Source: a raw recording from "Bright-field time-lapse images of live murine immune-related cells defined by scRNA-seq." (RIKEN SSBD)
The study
The depositors filmed single live mouse cells, then isolated each with an automated cell picker and profiled it by single-cell RNA sequencing, which gave its type. One set covers three cell lines (T cell, leukemia, hematopoietic progenitor), apparently imaged as a mixture (inferred from the file name); another covers primary blood CD4+ T, CD8+ T and B cells.

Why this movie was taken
It is one of many recordings linking a cell's label-free appearance to its sequenced type, and was not chosen for any event. This cell was assigned to the leukemia line. Greyscale bright field, one focal plane, Nikon Ti2-E, 20x objective; brightness is optical contrast and depends on focus, not a reporter. 30 frames, 1 min apart, 0 to 29 min. The field is a 32 x 32 µm crop, enlarged 4x from 100 x 100 px (0.08 µm per pixel as shown), with fixed contrast. It appears re-centred on the cell in each frame, so travel cannot be read; any other cell is of unknown type. No treatment, stimulus or control is recorded; medium, temperature and substrate are unknown.

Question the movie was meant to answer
What do the outline, surface and internal texture of a live leukemia-line cell look like over 29 min, and do they change?

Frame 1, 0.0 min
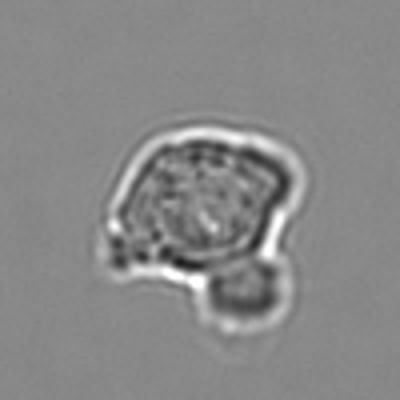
The system is a single live mouse leukemia-line cell, a transformed blood cell that normally grows in suspension or only loosely attached. In such cells a large nucleus fills most of the volume, leaving a thin rim of cytoplasm for mitochondria, vesicles and lipid droplets. Beneath the membrane, an actomyosin cortex sets the shape: even tension rounds the cell, while local actin assembly pushes out protrusions, and local weakening or detachment of the cortex lets pressure inflate blebs. Without a stimulus or label, the recording tests how far this machinery reshapes the cell's outline and texture in half an hour.

The cell starts out polarized rather than round. Its body, about 14 by 11 µm, has a broad convex side and an opposite, concave side between two projections. A curved boundary inside probably marks the nucleus, with mottled texture that may be chromatin and nucleoli plus overlying organelles. Dark granules, possibly vesicles or lipid droplets, crowd into one corner, so the cytoplasm is unevenly distributed. Beside it, a smoother lobe about 6 µm wide joins the body at a neck. It could be a large bleb, a uropod-like tail or a small attached neighbour; whether it retracts or moves independently should help distinguish these. The sharp, continuous margin suggests an intact membrane, but one frame cannot establish health or migration.

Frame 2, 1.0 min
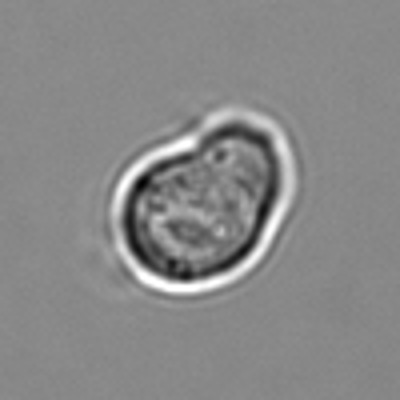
The cell has rebuilt its outline within a minute, pulling in its angular corners and rounding most of the body while one side now carries a broad bulge about 6–7 µm wide. Cortical actomyosin contraction probably drew the concave side and granule-filled corner inward, with the resulting pressure or new actin assembly pushing out the bulge. The smooth, convex margin fits more even cortical tension there, and the heavier edge contrast may mean a taller cell, though focus could also contribute.

The necked lobe has vanished with no separate body left nearby, which favours a retracted bleb or tail over an attached neighbour, although a neighbour could have drifted out of the crop. The bulge is mostly smooth but holds a dark granule and opens broadly into the body, so organelles can enter it; a sharp notch marks one side of its base. Rolling of a loosely attached cell could explain part of the change, including the rearranged granules, because one-minute sampling misses the intermediate shapes.

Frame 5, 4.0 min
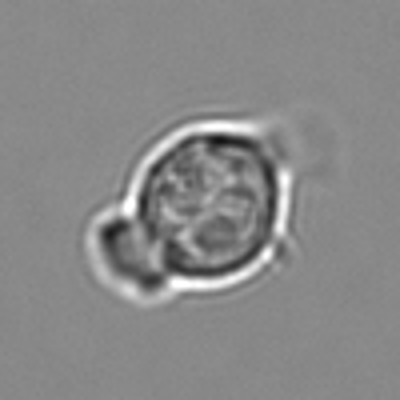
The cell is throwing out and taking back blebs in series, each appearing or disappearing within about a minute. The earlier bulge flattened into the body as a smooth crescent swelled at the opposite end; that was replaced by a smaller lobe on an adjoining flank, and now a necked lobe about 7 µm wide protrudes some 4 µm. This turnover strengthens the retracted-bleb reading of the first lobe.

Probably the membrane detaches from the cortex, pressure fills the gap with organelle-poor cytoplasm, and a new actomyosin cortex pulls it back. The crescent's inner arc fits an old cortex left behind, and the granules stay largely in the body. Actin-driven protrusion or rolling could contribute. The bulge's own site did not fall silent: a small dark nub stood in a gap of the margin there at 2 min and blurred into a faint, out-of-focus patch by 3 and 4 min, perhaps a thin protrusion lifted off the focal plane.

The body has rounded to about 12 µm without obvious fragmentation, so retractable blebbing fits better than late apoptosis. The smooth oval inside, already traceable at 1 min and now clearer, keeps to the same part of the body; it may be a nuclear lobe, nucleolus or vacuole.

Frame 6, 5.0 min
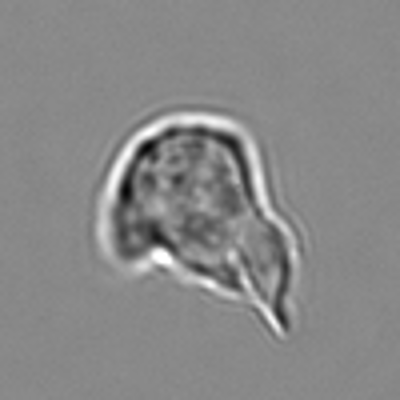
The cell has stretched out from its rounded form within a minute, to about 19 µm, with a 12 µm dome at one end and a tapering, pointed extension at the other. Blebbing alone no longer explains the shape changes: pressure inflates rounded lobes, whereas this smooth, organelle-poor extension narrows to a point along a straight ridge some 8 µm long. Measured against the fixed background pattern, its tip lies about 6 µm beyond the margin of a minute ago, while the far side of the body has drawn in by about 3 µm and the body has shifted the same way. So the cell pushed the point outward and moved towards it, rather than leaving an anchored tail behind as it moved off. An actin-rich sheet that has folded along the ridge fits best, perhaps with tension towards an attached tip. The small nub at this margin a minute ago may have been its out-of-focus beginning.

The necked lobe has apparently shortened and widened into a corner pocket, now containing mottled material, so the body's contents may be flowing back into a collapsing bleb. Rolling could have changed which side we see, however. The dark granules lie mainly in the dome, away from the extension. The smooth oval is no longer distinct, so it may have moved, deformed or simply left focus.

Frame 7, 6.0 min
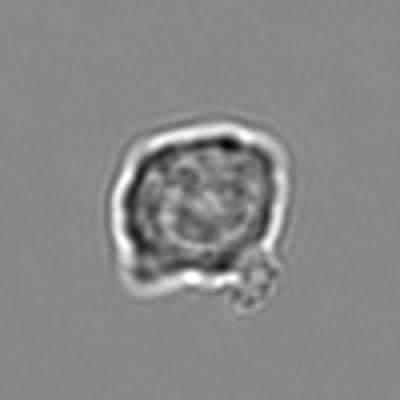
The cell has collapsed its pointed extension within a minute and gathered itself into a compact, boxy body about 13 by 12 µm. Against the fixed background pattern the tip came in by about 5 µm, while the body slipped back only about 1 µm, away from it; the body did not move up to the tip. The point was therefore withdrawn, probably as its actin support or its attachment failed and cortical contraction drew the membrane in.

At the corner where the extension emerged, the cell now carries a crumpled, low-contrast cluster about 4–5 µm across, dotted with fine dark specks. It is probably surplus membrane from the extension thrown into folds or tiny blebs, or an actin-rich ruffle; shed vesicles or stuck debris are also possible. Its texture is unlike the earlier smooth blebs.

The opposite corner pocket has shallowed as the margin beside it flattened, consistent with its contents rejoining the body. Inside, a curved boundary about 7–8 µm wide has become distinct and probably marks the nuclear edge, perhaps only because rounding or rolling brought it into focus.

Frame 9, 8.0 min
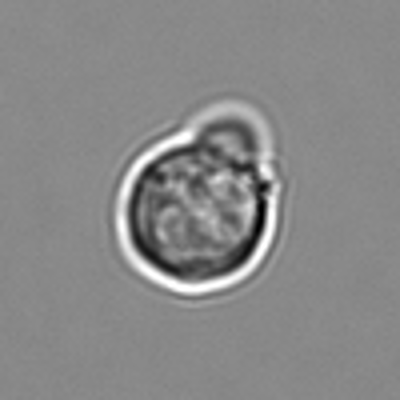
The cell first evened out its cortical tension, then released pressure through a new bleb. By 7 min it had drawn in the corners of its boxy outline and formed a smooth, rounded-triangular body about 14 µm across. The crumpled cluster was gone with no fragment left nearby, which favours reabsorbed membrane folds over shed debris, although rolling could hide it or the piece could have drifted out of the crop.

Within the next minute the body became a rounder sphere, about 12.5 µm across, and a smooth lobe about 6 µm wide swelled some 3–4 µm from its flank. The body narrowing as the lobe filled fits cortical contraction pushing cytoplasm through a local weak spot. The dark, uneven line across the lobe's base may be old cortex or organelles held back there. A small dark knot beside the base could be a membrane fold or a remnant of the cluster.

The nuclear edge is now harder to trace, perhaps from rotation or focus. Recovery of a smooth outline after the tail collapsed argues against progressive breakdown.

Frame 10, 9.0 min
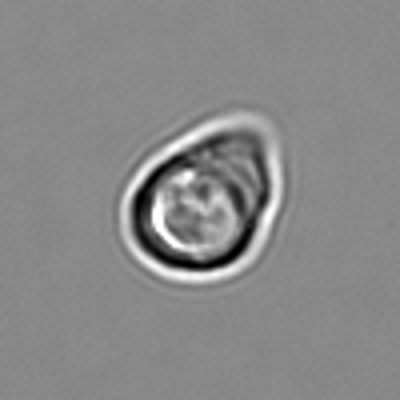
The cell has absorbed the base of its bleb into the body instead of simply pulling the lobe back. Within a minute the neck has gone, and the whole cell is now a teardrop about 14–15 µm long that tapers into a broad, blunt cap. Against the fixed background pattern the cap's outer margin held its place while the rear of the cell moved up by about 1 µm, so cytoplasm probably kept flowing in as the old cortex at the base gave way. The flanks drew straight under tension, and a shallow dent on one of them may be what is left of the neck.

The cap holds several faint, nested arcs that run roughly parallel to the body's edge. In Dictyostelium, a bleb leaves the old cortex behind as an F-actin scar (PMC5532237), so membrane detaching in steps might leave arcs like these; membrane folds or optical fringes are also possible. The small dark knot is gone, perhaps smoothed into the surface or rotated from view.

A rounded compartment about 7 µm across now stands out at the blunt end, probably the nucleus, matching the boundary seen at 6 min. The cell's projected area has also dropped by about 15%, as if it had become taller. Its brighter interior and darker rim may follow from that height or from focus, so they need not reflect a nuclear change.

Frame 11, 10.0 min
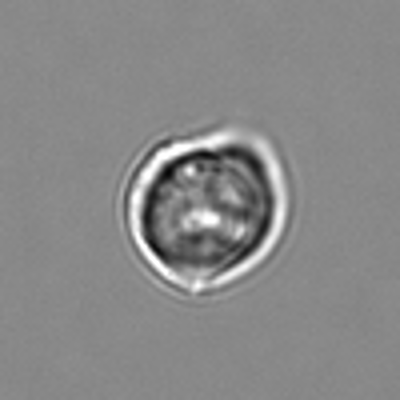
The cell has rounded up by bringing its rear forward into the cap, and is now pulled to a point on its rear side. The teardrop has shortened to a body about 13 µm across, leaving only a low shoulder where the cap was, with a slight dent on one flank. Against the fixed background pattern the cap's outer margin did not retreat but edged outward by 0.5–1 µm, while the opposite side drew in by 1.5–2 µm at nearly unchanged projected area. So the bleb seems to have been kept and filled, probably by contraction behind it, and the cell has moved a small step towards it. One or two faint arcs still follow the shoulder, now close to its margin; they could be old cortical layers, membrane folds or optical fringes.

The formerly round blunt end now has nearly straight flanks meeting at a small bright tip. Tension on a small attachment that resists the advancing rear would fit, though an actin-rich spike or membrane fold is possible. A thin line along one flank could be such a fold.

The rounded compartment's edge has faded and bright patches cross the interior. Because focus or rotation could cause this, it is not evidence of nuclear breakdown.

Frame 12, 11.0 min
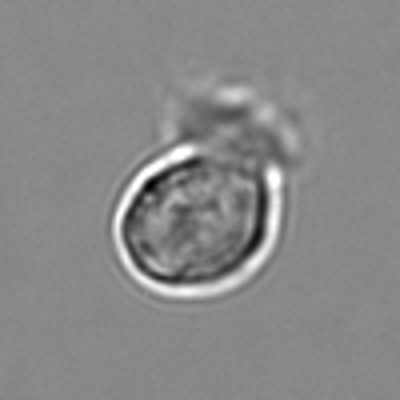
The cell has switched from a smooth, closed outline to a broad, ragged fan, which spread within a minute from the side that held the low shoulder. The fan is about 11 µm wide and reaches 5–6 µm outward, and the rear of the body has followed by another 1.5 µm against the fixed background pattern, so the cell is still moving towards this side. Its low contrast, uneven edge and mottled interior differ from the earlier smooth blebs, so a thin, actin-driven sheet or set of ruffles is more likely, perhaps lifted out of focus. A cluster of out-of-focus blebs remains possible. The blurred margin at the shoulder a minute ago may have been its beginning.

The body's sharp edge is interrupted for about 6–7 µm at the fan's base, suggesting that the two are continuous or overlap there. Local rupture could also look like this, but the body keeps its size, at about 13 by 12 µm, and its textured contents.

The pointed opposite end has rounded off, which fits release of a small attachment or relaxation of a fold. The bright interior patches have given way to finer mottling, probably from focus or rotation.

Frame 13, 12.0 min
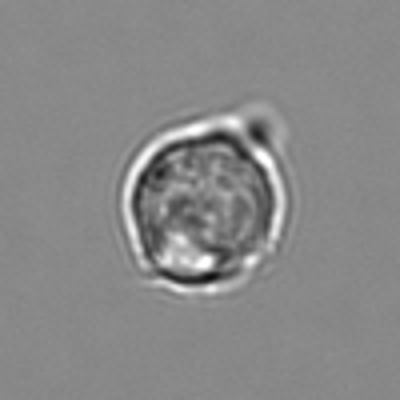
The cell has taken back most of its fan within a minute and resealed its outline, which argues against the rupture considered at 11 min. A continuous, sharp edge now crosses the fan's former base, and the body, about 13 µm across, keeps its finely mottled contents. Loss of actin support and cortical contraction probably folded the sheet in, though collapsed blebs or rolling could look the same. A small, out-of-focus nub about 3 µm wide, with a dark spot at its base, is probably the fan's remnant, and the margin beside it is drawn into a low peak.

At the opposite end, the margin now steps at both sides of a shallow cap about 8 µm wide, so pressure may be lifting membrane there as a new, broad bleb. A bright, patchy zone about 4–5 µm across lies just inside it. It could be organelle-poor cytoplasm or a vacuole, but the cap's curvature or a focus shift could brighten it too.

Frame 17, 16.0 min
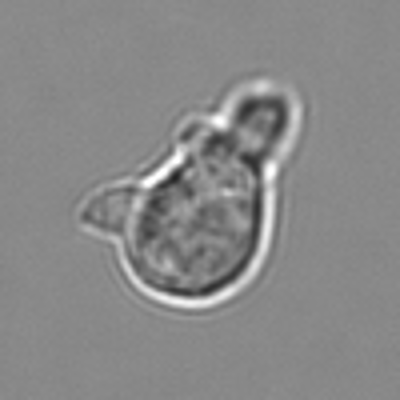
The cell is protruding repeatedly from one site while its body creeps the same way, which suggests a lasting front rather than a passive weak spot. The nub there regrew by 13 min into a blurred cluster about 7 µm wide, became a faint, ragged fan at 14 min and shrank to a nub again at 15 min. By 16 min a sharper lobe about 6 µm wide had extended there. This is the same flank that carried the bleb at 8 min, the cap and the first fan. Against the fixed background pattern, the rear of the cell has come about 2 µm towards it since 12 min and about 5 µm since 8 min. The dark granules keep roughly the same side throughout, which argues against large-scale rolling.

The body now narrows toward this lobe, and mottled material fills its neck, so contraction may be driving cytoplasm and organelles into it. Beside it is a blister about 3 µm wide. Farther along this flank, where the margin was notched at 15 min, the cell has put out a thin, pointed wedge about 4 µm long. The body's edge still crosses its base, fitting either an actin-rich sheet or a bleb over old cortex.

The opposite end was not wholly quiet: its cap and bright zone were gone by 13 min, making a lasting vacuole unlikely, but a shallow, thin-lined fringe edged the same end at 14 min and had gone by 15 min.

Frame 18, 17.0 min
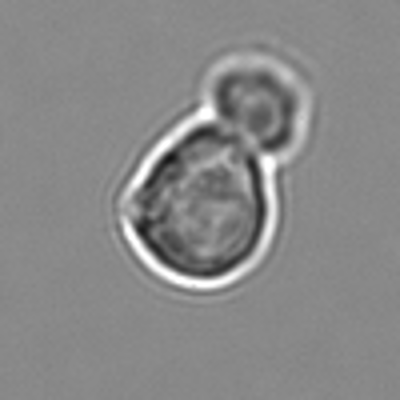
The cell has concentrated its protrusive activity into a single lobe while smoothing the rest of its surface. The persistent site's lobe has widened within a minute from about 6 to 8 µm, as the blister and pointed wedge disappeared and the body's flanks drew into a smooth, taut outline. Actomyosin contraction around the body probably forced cytoplasm through this weak spot; merging of the blister with the lobe could also have contributed.

An uneven boundary now crosses much of the lobe's base, where mottled material filled the neck at 16 min. It may be old or newly assembled cortex, a constricting neck, or simply the edge of an overlapping lobe. The lobe's ring-like interior, about 3 µm across, could be a displaced organelle or vacuole, but its softer focus leaves an optical origin possible.

The wedge's former site is now a blunt corner with a roughly 2 µm weak stretch of edge and dark granules behind it, perhaps folded membrane or a residual attachment.

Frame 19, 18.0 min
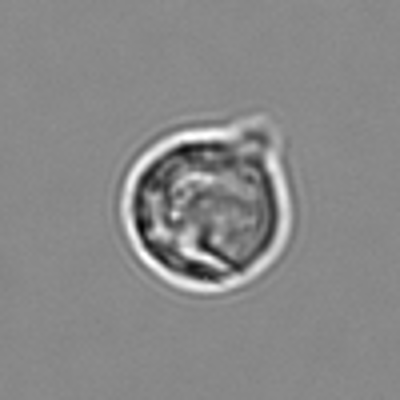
The cell has emptied its large lobe back into the body within a minute, leaving a low-contrast nub about 3 µm wide at the same persistent site. A cortex rebuilt under the lobe's membrane probably contracted and returned its contents: the teardrop has filled out into a nearly round body about 12.5 µm across, and no separate piece lies nearby. This weakens the idea of a neck constricting towards separation, although a detached lobe could have drifted out of the crop. The blunt corner has rounded too, as expected if its attachment or fold was released and tension evened out.

Inside, a sharp, straight line about 5 µm long now runs inward from the margin roughly opposite the nub, setting off a dark, granular wedge. It is probably a surface crease or the edge of a fold or bleb overlapping the body; a nuclear cleft is less certain. Bright arcs and specks ring part of the central region, perhaps organelles around the nucleus, but rotation or focus could have revealed them.

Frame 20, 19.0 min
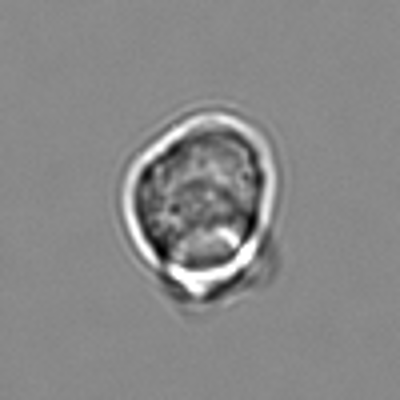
The cell has shifted its protrusive activity from the persistent site to the far side of the body, towards the end that had briefly carried a shallow cap at 12 min and a fringe at 14 min. The nub has been taken in, leaving a smooth, low dome, and against the fixed background pattern the body has slipped back about 1 µm towards the new protrusion. A thin, low-contrast skirt, about 9–10 µm wide and reaching 2–3 µm out, now fringes the margin where the straight line ended at 18 min. A small dark granule near the flank keeps its place, which argues against the nub simply rotating round to this side.

The skirt's faint, uneven edge fits an actin-rich sheet or folded membrane better than a pressure-filled bleb. The body's edge still crosses its base, and the peak there suggests tension or a fold rooted in the sheet. The straight line has given way to a short arc, favouring a surface fold over a nuclear cleft; perhaps it was this sheet tucked against the body.

Just inside, a smooth pale zone about 5 µm wide may be organelle-poor cytoplasm feeding the protrusion, a vacuole, or an optical effect of the overlap.

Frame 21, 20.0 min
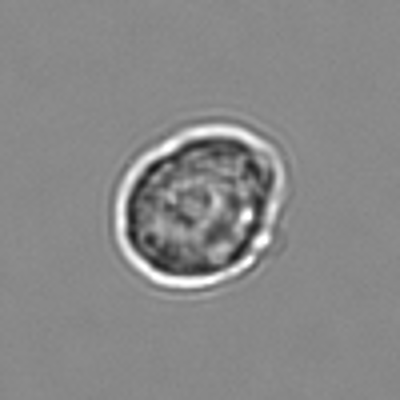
The cell has withdrawn its skirt within a minute and rounded back to a compact body about 13 µm across, with no separate fragment nearby. Loss of actin support and cortical contraction probably folded the thin sheet into the surface. The peak has gone as well, so whatever tension or fold held it has been released. A bright knot about 1 µm wide sits in a small break in the margin at one end of the skirt's former base, with a faint trace outside it; this is probably the last of the folded membrane or a small attachment.

Nearby, the cell now carries a low, thin-edged shoulder about 4–5 µm wide, with a dark band beneath it. This could be a shallow bleb lifting off old cortex, though a fold or retracting bulge would look similar.

The broad pale zone has broken into smaller bright patches, which makes a large, stable vacuole less likely. The interior has otherwise been rearranged too much to track individual granules, so some rotation or focus change is possible.

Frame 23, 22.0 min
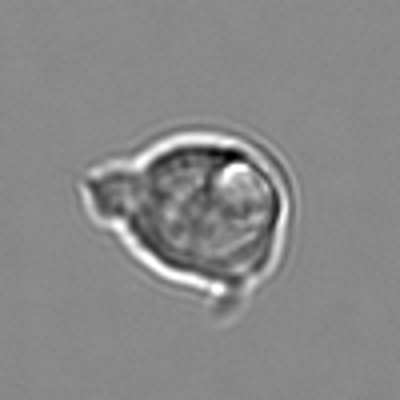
The cell has gone from protruding at two opposite ends to pushing mainly through one, so its cortex is being weakened or activated at several sites at once. By 21 min a blurred nub about 3 µm wide opened through a gap in the margin, well away from both the earlier skirt and the persistent site of 8–18 min unless the cell had rotated; it lies nearer to where the wedge stood at 16 min. Directly opposite the nub, a crumpled flap stood out near the 20 min shoulder, suggesting that the shoulder was the start of an actin-rich fold rather than a simple bleb.

A minute later the flap was gone and the nub had grown into an angular lobe about 4 µm long. Mottled material fills its open neck, so contraction may be driving cytoplasm in; its corners suggest some actin support or attachment. A small, out-of-focus nub now emerges beside a bright knot, possibly the earlier knot shifted by rotation.

Near the flap's former site, a rounded compartment about 4–5 µm across has appeared with a bright crescent. It could be the flap folded over the body, a vacuole or a nuclear lobe.

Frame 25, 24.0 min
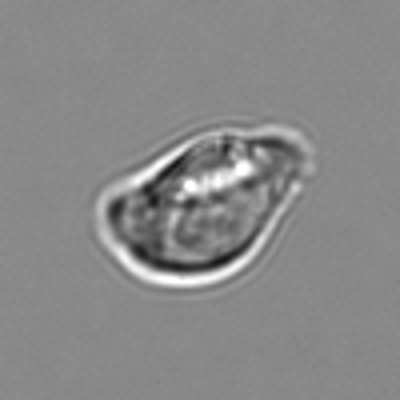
The cell has drawn in a lobe at one end and stretched out at the other, and it has moved towards the stretched end. By 23 min it had taken in the small nub and knot, and its angular lobe had become a smooth, round bulge about 5–6 µm wide with a boundary across the neck. By 24 min that neck had opened into a broad, blunt end filled with mottled material, and the cell had elongated to about 18 µm, with a tapered projection about 5 µm wide at the opposite end.

Against the fixed background pattern the lobed end came in by about 3.5 µm, the projection advanced about 2.5 µm and the body moved about 2 µm the same way. The lobe therefore lay at the trailing end. It may have been a bleb that merged with the body, its boundary being old or rebuilding cortex, or a short-lived, uropod-like rear knob: migrating leukocytes normally carry an actin-rich sheet in front and a uropod behind (PMC2808253). The projection's ragged, interrupted tip fits such a sheet, or an attachment, better than a smooth bleb.

A rounded compartment about 8 µm across, clear at both times, is probably the nucleus; the smaller one at 22 min may have been part of it. A beaded bright row about 6 µm long now runs beside it, perhaps a puckered membrane fold as the cell stretches, or lined-up vesicles or droplets; focus could exaggerate it.

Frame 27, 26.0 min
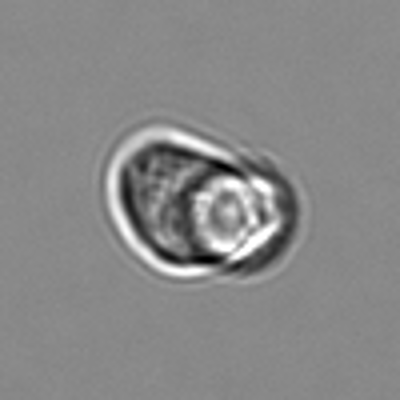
The cell has replaced its ragged, stretched tip with a smooth, rounded cap while drawing its body in and swinging that end round. By 25 min it was still about 18 µm long, but a thin, low-contrast margin was lifting along one side of the projection. By 26 min it had shortened to about 16 µm and the cap, some 8–9 µm wide, covered that end. Against the fixed background pattern, the other end stayed almost still while the capped end withdrew about 4 µm on one flank and advanced about 3 µm on the other, so the cell pulled in its old projection and pushed out beside it. The body's sharp, pointed edge still runs beneath the cap: either membrane lifted off old cortex under pressure, or an actin-rich sheet overlaps the body.

Near the base of this end, the beaded row gave way by 25 min to a bright-rimmed, rounded structure about 6 µm across, which became a clearer ring by 26 min. The larger nuclear outline was still visible beside it at 25 min, so the ring is probably not the nucleus. A vacuole, or a bleb or fold overlapping the body, could produce it; its beaded rim could be folded membrane or clustered vesicles, with focus exaggerating the brightness. This makes the earlier row more likely to have been part of such a rim than a separate line of droplets.

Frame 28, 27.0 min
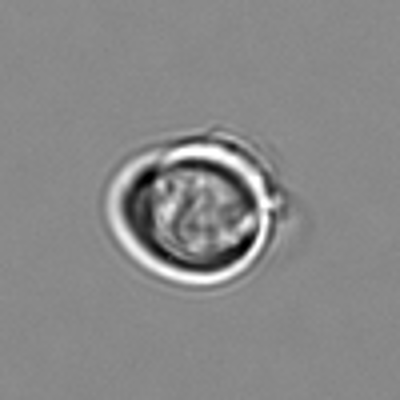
The cell has taken its cap back in within a minute and rounded from about 16 µm long to a smooth body some 13 by 11.5 µm. Cortex rebuilt under the cap membrane probably contracted and returned its contents, while the pointed edge beneath was pulled into the curve as tension evened out.

Retraction looks incomplete: a thin rim about 7 µm long still follows one flank, and a bright knot about 1–1.5 µm wide sits on the margin near the former tip, with a faint, out-of-focus patch beyond it. These are probably leftover membrane folds or a small attachment, though the patch could be a new thin protrusion.

The bright ring has vanished as the cell rounded, favouring a fold or overlapping bleb over a lasting vacuole, although rotation or focus could hide one. A mottled, rounded region about 8 µm across now fills much of the body and is probably the nucleus with overlying organelles; its curved dark furrow could be a nuclear cleft or a surface crease.

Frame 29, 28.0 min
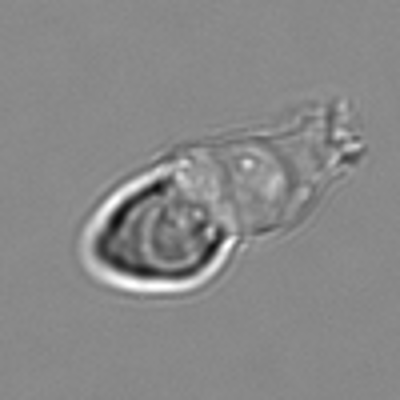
The cell has put out its longest extension described so far, stretching within a minute from a 13 µm rounded body to about 24 µm end to end. The extension leaves from the side that held the bright knot and faint patch at 27 min, so the patch was probably its beginning. The body's sharp edge opens where the two join and the body has narrowed to roughly 10 µm, so cytoplasm has probably flowed outward.

Two mechanisms seem to be combined. The straight, low-contrast flanks and crumpled tip, 4–5 µm wide, fit a thin actin-rich sheet, perhaps anchored at the tip. The two curved boundaries crossing it, which enclose a rounded compartment about 7 µm tall holding a bright granule, could be old cortex left by blebs inflating in steps. Overlapping folds, or an overlapping neighbour, are possible too.

The body keeps its textured contents, which argues against rupture. A curved, bright-edged compartment about 5 µm wide inside may be a nuclear lobe or a fold.

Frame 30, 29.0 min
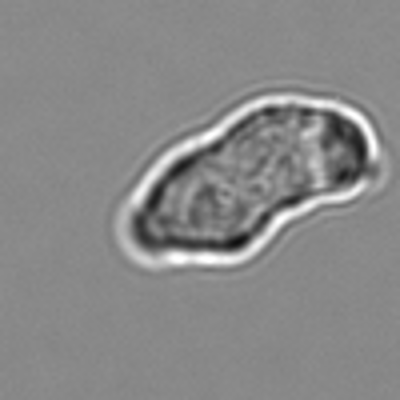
The cell has filled its thin extension instead of withdrawing it, and has moved into it. Within a minute the sheet-like protrusion became a full lobe, and the whole cell is now a bilobed body about 21 µm long with a continuous, sharp edge. Against the fixed background pattern the leading margin held its place while the rear came forward by about 2 µm. Contraction at the rear probably drove cytoplasm forward, although the old body is no narrower than a minute ago, at about 10 µm. Mottled contents run through the shallow waist and the two curved boundaries have gone, as expected if old cortex there dissolved. This continuity makes an overlapping neighbour less likely, and such a broad waist formed in a minute is weak evidence for division.

Near the leading end, a bright band about 6 µm long sets off a dark cap, perhaps old cortex or the folded former tip. A small dark nub interrupts the margin there, possibly a residual attachment. The rear corner's fainter rim may be a shallow bleb or a height difference.

Extending, holding the front and bringing up the rear is the pattern of a crawling step, though the recording ends before the rear has fully followed. Over 29 min, the cell repeatedly remade its outline without obvious fragmentation.

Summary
This leukemia-line cell acts as a pressurised body inside a contractile cortex that it keeps breaking and rebuilding. Probably, actomyosin tension raises internal pressure, membrane lifts from weak cortex as a bleb, and a new cortex then pulls it back or the lobe merges with the body. The cell made rounded lobes serially at 0–4, 8–10, 16–18 and 22–24 min, most lasting only a minute or two.

A second activity, probably actin-driven or attachment-dependent, produced thin or pointed extensions: a folded point at 5 min, fans at 11 and 14 min, a wedge at 16 min, a skirt at 19 min and a ragged projection at 24 min. Between bursts, tension evened out and the cell rounded to about 12–13 µm (10, 18, 20 and 27 min). From 8 to 18 min one flank protruded repeatedly, as bleb, fan and lobe; activity then moved to other sides.

The cell also travelled, as a faint fixed pattern in the background shows. It shuffled back and forth, but between 8 and 20 min its body shifted about 6 µm towards the active flank. At 28 min it stretched to about 24 µm, then held its front, filled the extension and brought its rear up by about 2 µm, ending bilobed at 29 min.

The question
The outline changes almost every minute, from angular with a necked lobe (0 min) to round with one bleb (8 min), a teardrop with a lobe, blister and wedge (16 min), a body with two protrusions (22 min) and a bilobed form (29 min). Its projected area varies between about 120 and 180 µm², smallest when round. The surface alternates between smooth, taut margin and local blebs, folds or ragged sheets. The interior stays mottled and granular, often with a rounded compartment that is probably the nucleus.

The movie answers clearly for outline, partly for surface, because one-minute sampling skips intermediates, and only partly for texture, because focus, cell height and rotation also alter it. This behaviour is not shared by every cell of the line: of three others recorded, one stayed round and almost still, one rounded up after early movement and kept thin folds at one side, and one crawled with a lasting rear knob and thin front sheets. Four cells cannot say which state is typical.

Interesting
1. The cell protruded repeatedly from one flank at 8–18 min and its body moved that way, so this may be an emerging front, with a lasting weak or signalling-active cortical patch. I am fairly confident of the shared direction, less of the cause, since rolling is not excluded. Imaging labelled actin, myosin and ezrin every few seconds, with a fixed surface marker, would test it.

2. The cell seems to combine pressure-driven blebs with thin sheets or anchored tips, even in one extension (28–29 min). It may switch modes as attachment or tension changes. I am fairly sure of the two shapes, less of their mechanisms. Blebbistatin should reduce blebs; Arp2/3 inhibition should reduce sheets and might increase blebs, as partial loss of Arp2/3 activity does in T cells (PMC7028084). Varying adhesion would test anchoring.

3. The cell sometimes kept a protrusion and brought its rear up to it (8–11 and 28–29 min), and at 23–24 min a lobe at the trailing end came in as the front advanced. These look like single steps of amoeboid movement without a stable front and rear. Confidence is moderate for the displacements and low for a lasting polarity, because the movie ends mid-step. Uncropped, longer recordings with a nuclear dye would show whether nucleus and cell advance, and help exclude early division or death.

